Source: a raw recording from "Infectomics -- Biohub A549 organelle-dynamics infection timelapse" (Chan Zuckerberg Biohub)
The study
Live human lung adenocarcinoma A549 cells carrying fluorescent reporters are imaged over time on a light-sheet and label-free microscope, with or without flavivirus, to record organelle dynamics during infection. Virtual-stain channels exist but are not shown.

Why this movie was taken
It is one of 16 fields from well B3, given Zika virus at MOI 5; four fields of well A3 are uninfected controls. Fields of one well can overlap. It was not selected for any event. Left: fluorescence, green = TOMM20 (mitochondria), magenta = pAL17 (viral infection reporter). The archive labels the wells G3BP1; TOMM20 is inferred from the plate name and signal pattern. From general knowledge, not the record, such sensors are anchored in the endoplasmic reticulum and move into the nucleus once the viral protease cuts them. Right: label-free phase, same field, one plane. 67 frames, 30 min apart, 3 to 36 h after infection (first-frame time taken from the archive); 0.227 µm per pixel. Fluorescence is a projection that may not span the full cell depth, at gamma 0.7 with fixed contrast; bright parts can saturate. Bleaching, drift and focus are uncorrected.

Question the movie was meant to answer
Do reporter location and brightness, mitochondria, and cell shape or number change over this period, and if so, when and in which cells?

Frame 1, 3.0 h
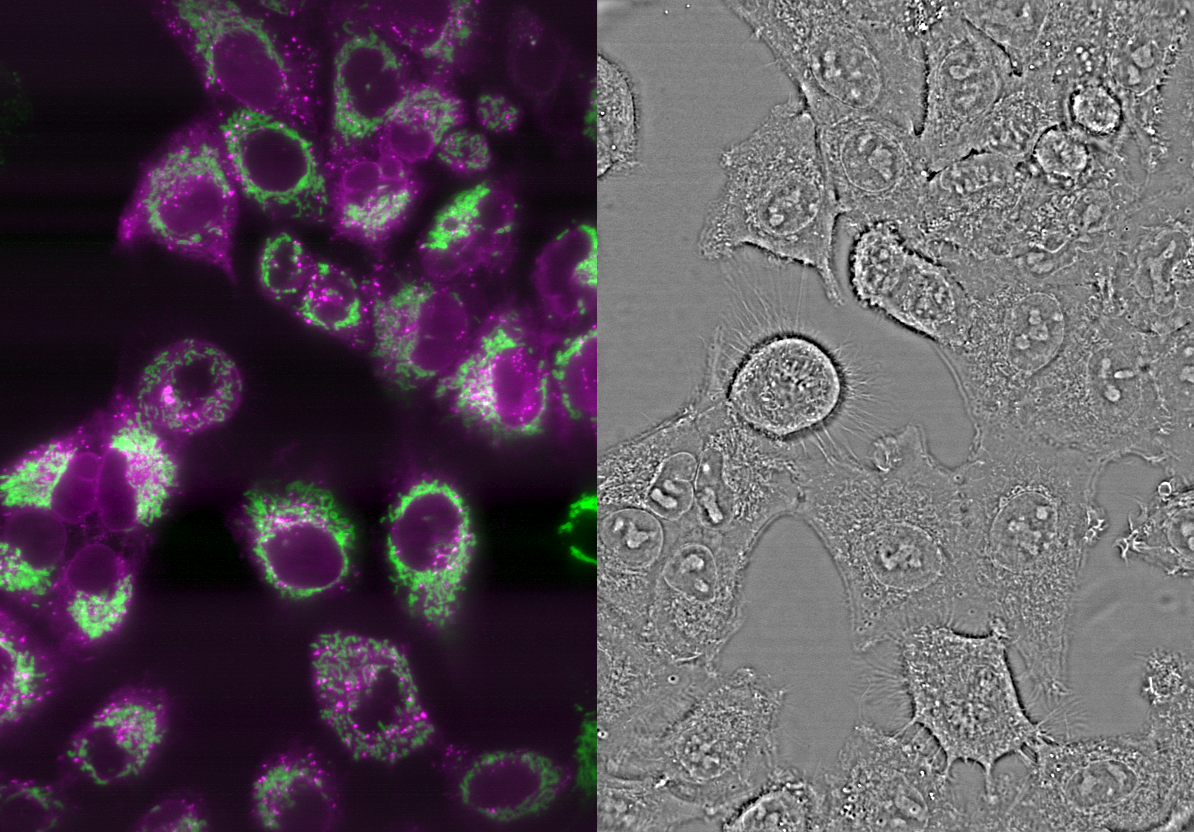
These are A549 lung epithelial cells, spread in a loose sheet with open gaps, three hours after Zika virus was added at MOI 5. In known infections, Zika enters by endocytosis, translates its polyprotein at the endoplasmic reticulum (ER) and remodels that membrane into replication sites. Its NS2B-NS3 protease should also cut pAL17, freeing the reporter to enter the nucleus. The movie therefore asks which cells build up protease activity, and whether mitochondria, shape or survival change with it.

For now most cells look healthy: flat, with smooth oval nuclei and prominent nucleoli. TOMM20 outlines threadlike mitochondria, packed around the nucleus or to one side of it. pAL17 is weak and mixed, with perinuclear puncta, faint cytoplasmic haze and a dim, even signal in many nuclei. Little viral protease is expected this early (with a related ER-anchored reporter, nuclear entry began about 8 h after dengue infection; PMC9640912), so that nuclear signal is probably baseline (uncut leakage or free reporter), and only a rise above it would suggest infection.

The cells already differ. One is rounded on radiating retraction fibres, its mitochondria scattered around a clear centre, probably entering or in mitosis, though detachment is possible. A compact pair nearby may be recent daughters. Two small round cells side by side in the upper sheet, each with its own mitochondria, are probably daughters that have only just separated.

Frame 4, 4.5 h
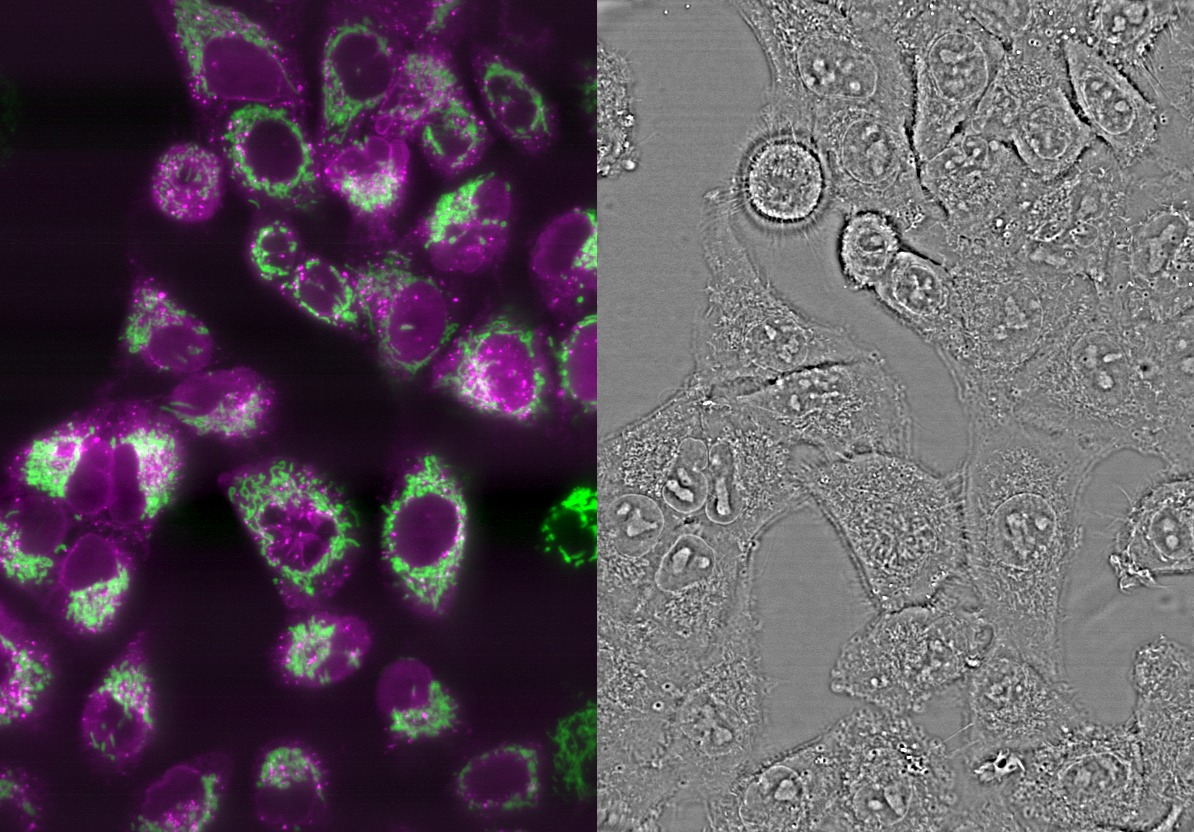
Cell division dominates this interval, so most of the shape change is cell cycle rather than infection. The rounded cell was mitotic: by 3.5 h it had split into two blebbing daughters, which respread within an hour and rebuilt nuclei with nucleoli. The angular cell on retraction fibres in the lower sheet also divided. The two small round cells in the upper sheet flattened into nucleated cells, as fresh daughters would.

Two more cells are entering mitosis. One at the gap edge rounded up by 4.0 h, and the central flat cell has just lost its nuclear outline, with pAL17 puncta now inside the former nuclear area, as expected if the envelope broke down.

That cell also lost its even nuclear pAL17, while the new daughters regained theirs as nuclei re-formed. This fits a soluble pool re-imported after mitosis, so nuclear signal in daughters is weak evidence of protease activity. One daughter inherited the bright pAL17 clump. Elsewhere, mitochondria remain threadlike, with no clear infection response.

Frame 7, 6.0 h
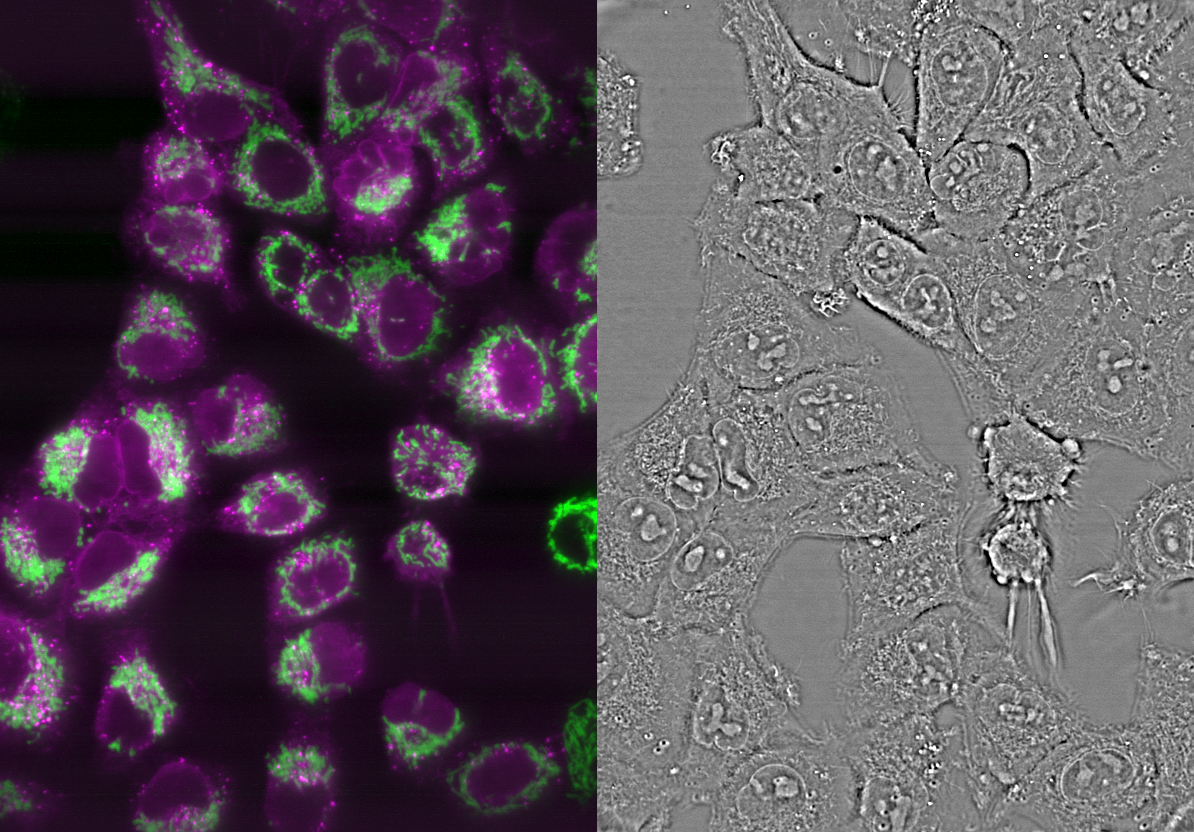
Division still accounts for nearly all the change. The rounded gap-edge cell had split by 5.0 h, and its daughters have since flattened against the sheet. The central cell rounded up with its mitochondria ringing a clear centre, probably the spindle and chromosomes, then became two blebbing daughters by 5.5 h that are now spread. Its neighbour moved faster: its nucleus was intact at 5.0 h and gone at 5.5 h, with pAL17 puncta in its place, and now two blebbing daughters of unequal apparent size hang on retraction fibres. That is under an hour from envelope loss to cleavage, so this early infection, if present, is not blocking mitosis in these cells.

pAL17 repeats its cycle: the even nuclear signal disappears at division and is returning in the central cell's daughters as nuclei re-form. This strengthens the re-import reading. Interphase cells show no clear nuclear rise, and their mitochondria remain threadlike, so protease activity is not yet evident.

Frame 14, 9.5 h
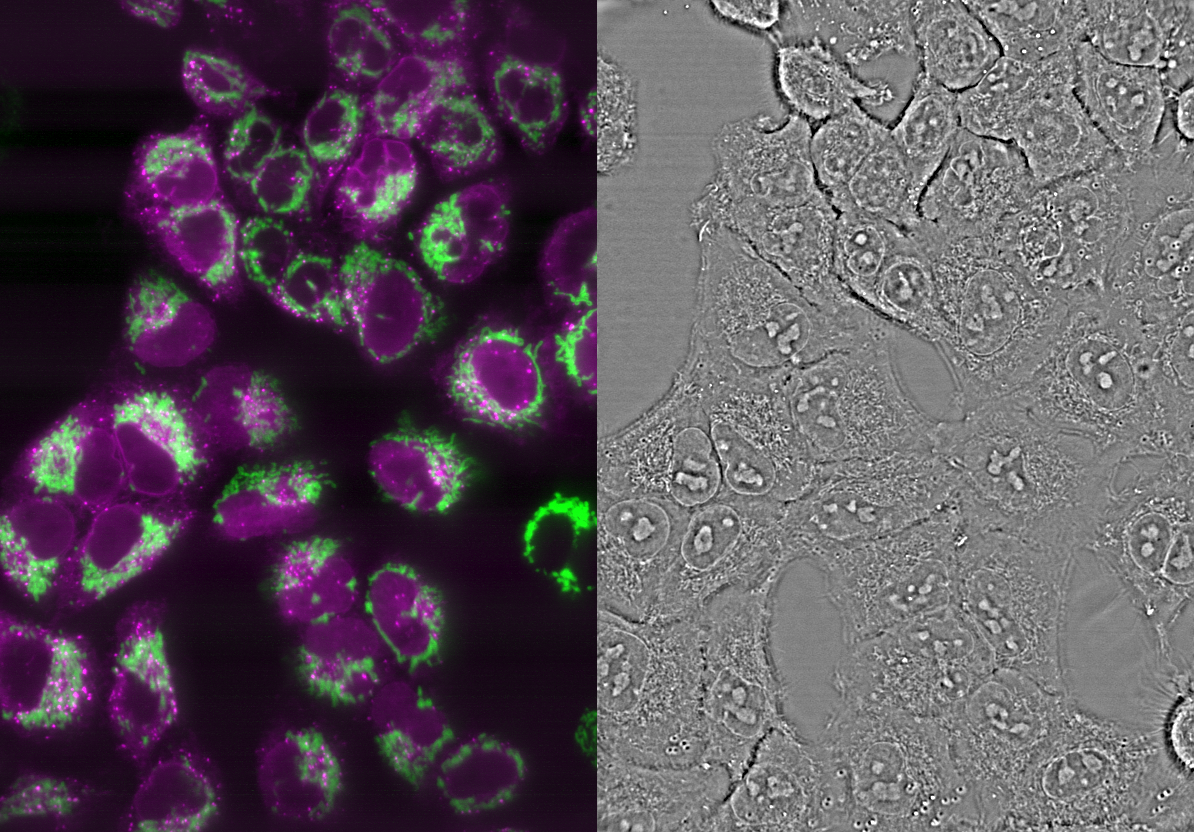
Cells keep cycling through mitosis, and the new daughters are closing the sheet. The unequal pair on retraction fibres had flattened by 6.5 h, with nuclei and even nuclear pAL17 restored, so their apparent size difference was probably partly rounding. Three more upper-sheet cells divided: one had produced two rounded daughters by 8.0 h, another rounded at 8.0 h and was a blebbing pair by 8.5 h, and the elongated gap-edge cell rounded at 8.5 h and split by 9.0 h. As daughters spread, the central gap shrinks.

In the central daughters, TOMM20 shifts from a ring around the nucleus toward one side over about three hours, probably as the interphase microtubule array redistributes mitochondria. The network stays threadlike.

Several interphase nuclei keep a thin pAL17 rim, expected if reporter remains anchored in the nuclear envelope, which is continuous with the ER. With no clear nuclear rise beyond post-mitotic recovery, protease activity is still not evident.

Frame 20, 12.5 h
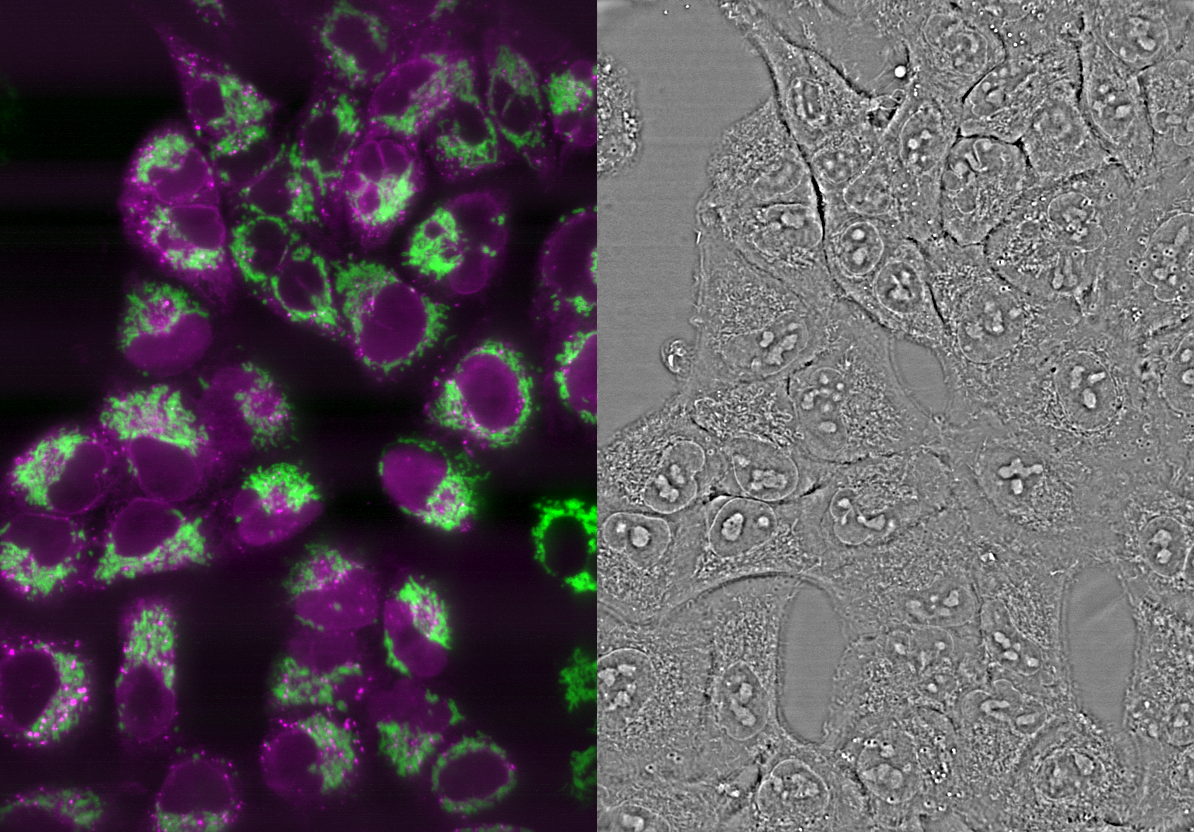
Division pauses in the visible sheet, and the cells mainly respread, crawl and rearrange. The last rounded cell, at the sheet's right margin, flattened by 10.5 h, and I see no new mitotic rounding inside the field afterwards. The upper gap-edge cells stretch out, and advancing margins narrow the two lower gaps. With so few cells, the lull could be chance or crowding and need not be viral arrest.

TOMM20 continues to gather on one side of the nucleus. The central cell from the earlier division gains a compact cap by about 11.5 h, and a lower neighbour turns a near-complete ring into a cap between 11.0 and 12.5 h. Threads remain visible, so this is probably transport toward the microtubule-organizing centre, not fragmentation; an early viral contribution cannot be excluded.

pAL17 still shows no sustained nuclear rise. One right-edge cell has strong TOMM20 but almost no pAL17, so it probably lacks the reporter and cannot reveal infection.

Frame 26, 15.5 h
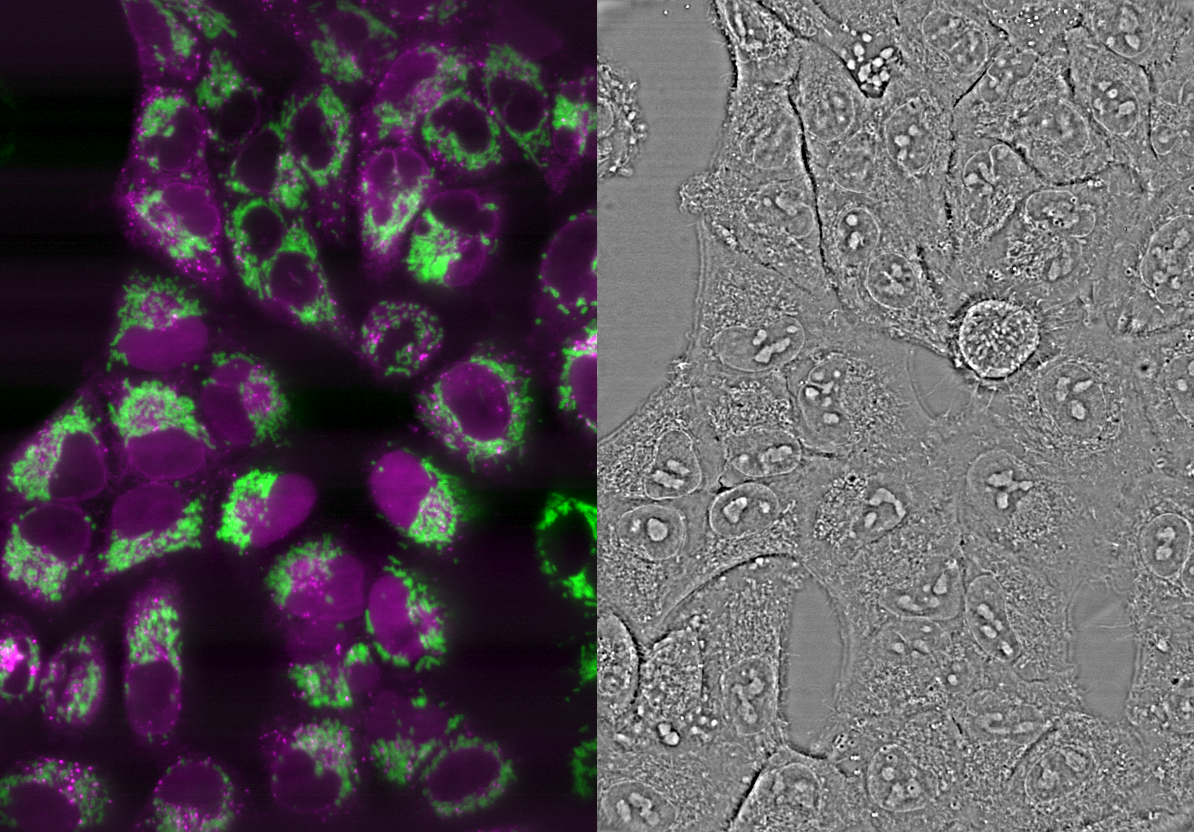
Division resumes, so the earlier pause was not a lasting viral arrest. The lower-left cell rounded by 14.5 h and became a blebbing pair by 15.0 h. Its daughters are now respreading, and one carries a bright pAL17 clump. The upper-central cell still had its nucleus at 14.5 h. By 15.0 h pAL17 puncta lay inside the former nuclear area, and it is now round on retraction fibres, with mitochondria scattered around a clear centre and the even nuclear pAL17 gone, as expected after envelope breakdown.

A few interphase cells in the middle of the sheet now show a modest, sustained rise in even nuclear pAL17, clearest in the central cell with the compact mitochondrial cap and its right-hand neighbour. Several nearby nuclei stay dim with a thin rim. This is the first plausible sign of protease release, though reporter expression, nuclear thickness or focus could contribute. The central cell's cap also swings around the nucleus and tightens, while threads remain visible at its edge, so fragmentation is not evident.

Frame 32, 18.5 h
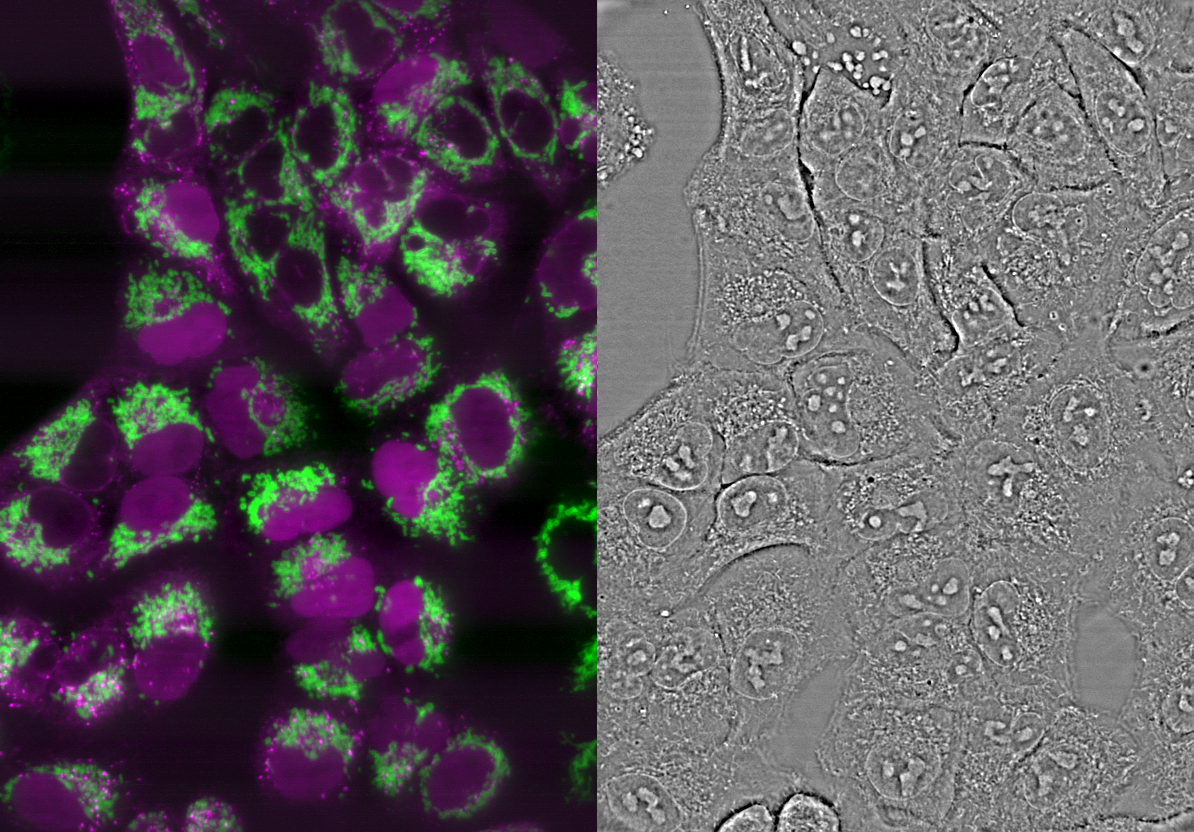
Viral protease activity now looks likely in a growing group of cells: the even nuclear pAL17 rise has spread from the central pair to cells below them, along the left gap edge and into two upper-sheet cells, increasing gradually without any division in these cells. In the cell below the central capped one, perinuclear puncta fade as its nucleus brightens, as expected if anchored reporter is cut and imported. Two left-hand neighbours stay dim with thin rims, which argues against a field-wide imaging change and suggests unequal infection timing or reporter level.

Several bright nuclei become indented on the side facing the mitochondria, and the upper-left cell has a granular zone there. In other Zika-infected cells, clustered ER converges into a large perinuclear replication compartment (PMC10754076), which in A549 gathers on one side of the nucleus (PMC13288479). The same process is plausible here, with the denting as a possible consequence, but uninfected cells also show some indented nuclei beside mitochondrial caps, so the dent alone is weak evidence. The central cell's cap opens into a broad arc with shorter-looking pieces; fragmentation is possible.

Mitosis continues. The upper-central cell split by 16.0 h and its daughters regained nuclear pAL17; a lower-margin cell rounded by 17.0 h and split by 18.0 h.

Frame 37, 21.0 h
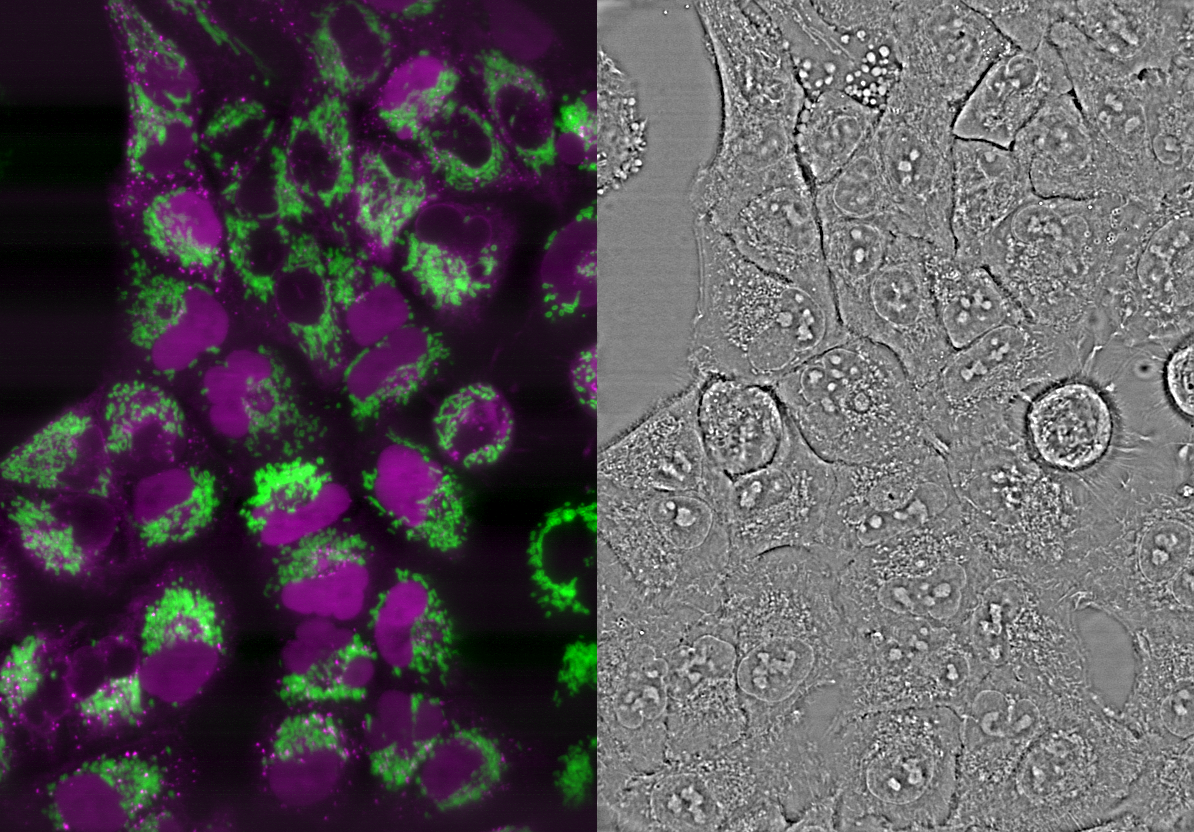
Cells with raised nuclear pAL17 can still enter mitosis, so the reporter rise does not mark a cell-cycle block. The left gap-edge cell, one of those I listed as gaining signal, kept its bright nucleus until 20.0 h. By 20.5 h the even signal had gone and pAL17 puncta lay in its place, and the cell is now rounding up, as expected after envelope breakdown. Some of its earlier rise could therefore have been growth before division, which weakens it as evidence of infection. The ring-mitochondria cell on the right followed, its signal fading by 20.5 h before it rounded onto retraction fibres, and another cell is round at the right margin. The lower-margin pair flattened by 19.0 h.

The central capped cell, its right-hand neighbour and the cell below stay bright without dividing, so protease cleavage remains the better explanation there. The two left-hand neighbours are still dim with thin rims. The central cell's mitochondria remain compact and thick, and the bright nuclei stay indented beside their mitochondria, consistent with persistent juxtanuclear remodelling. I see no clear cell death.

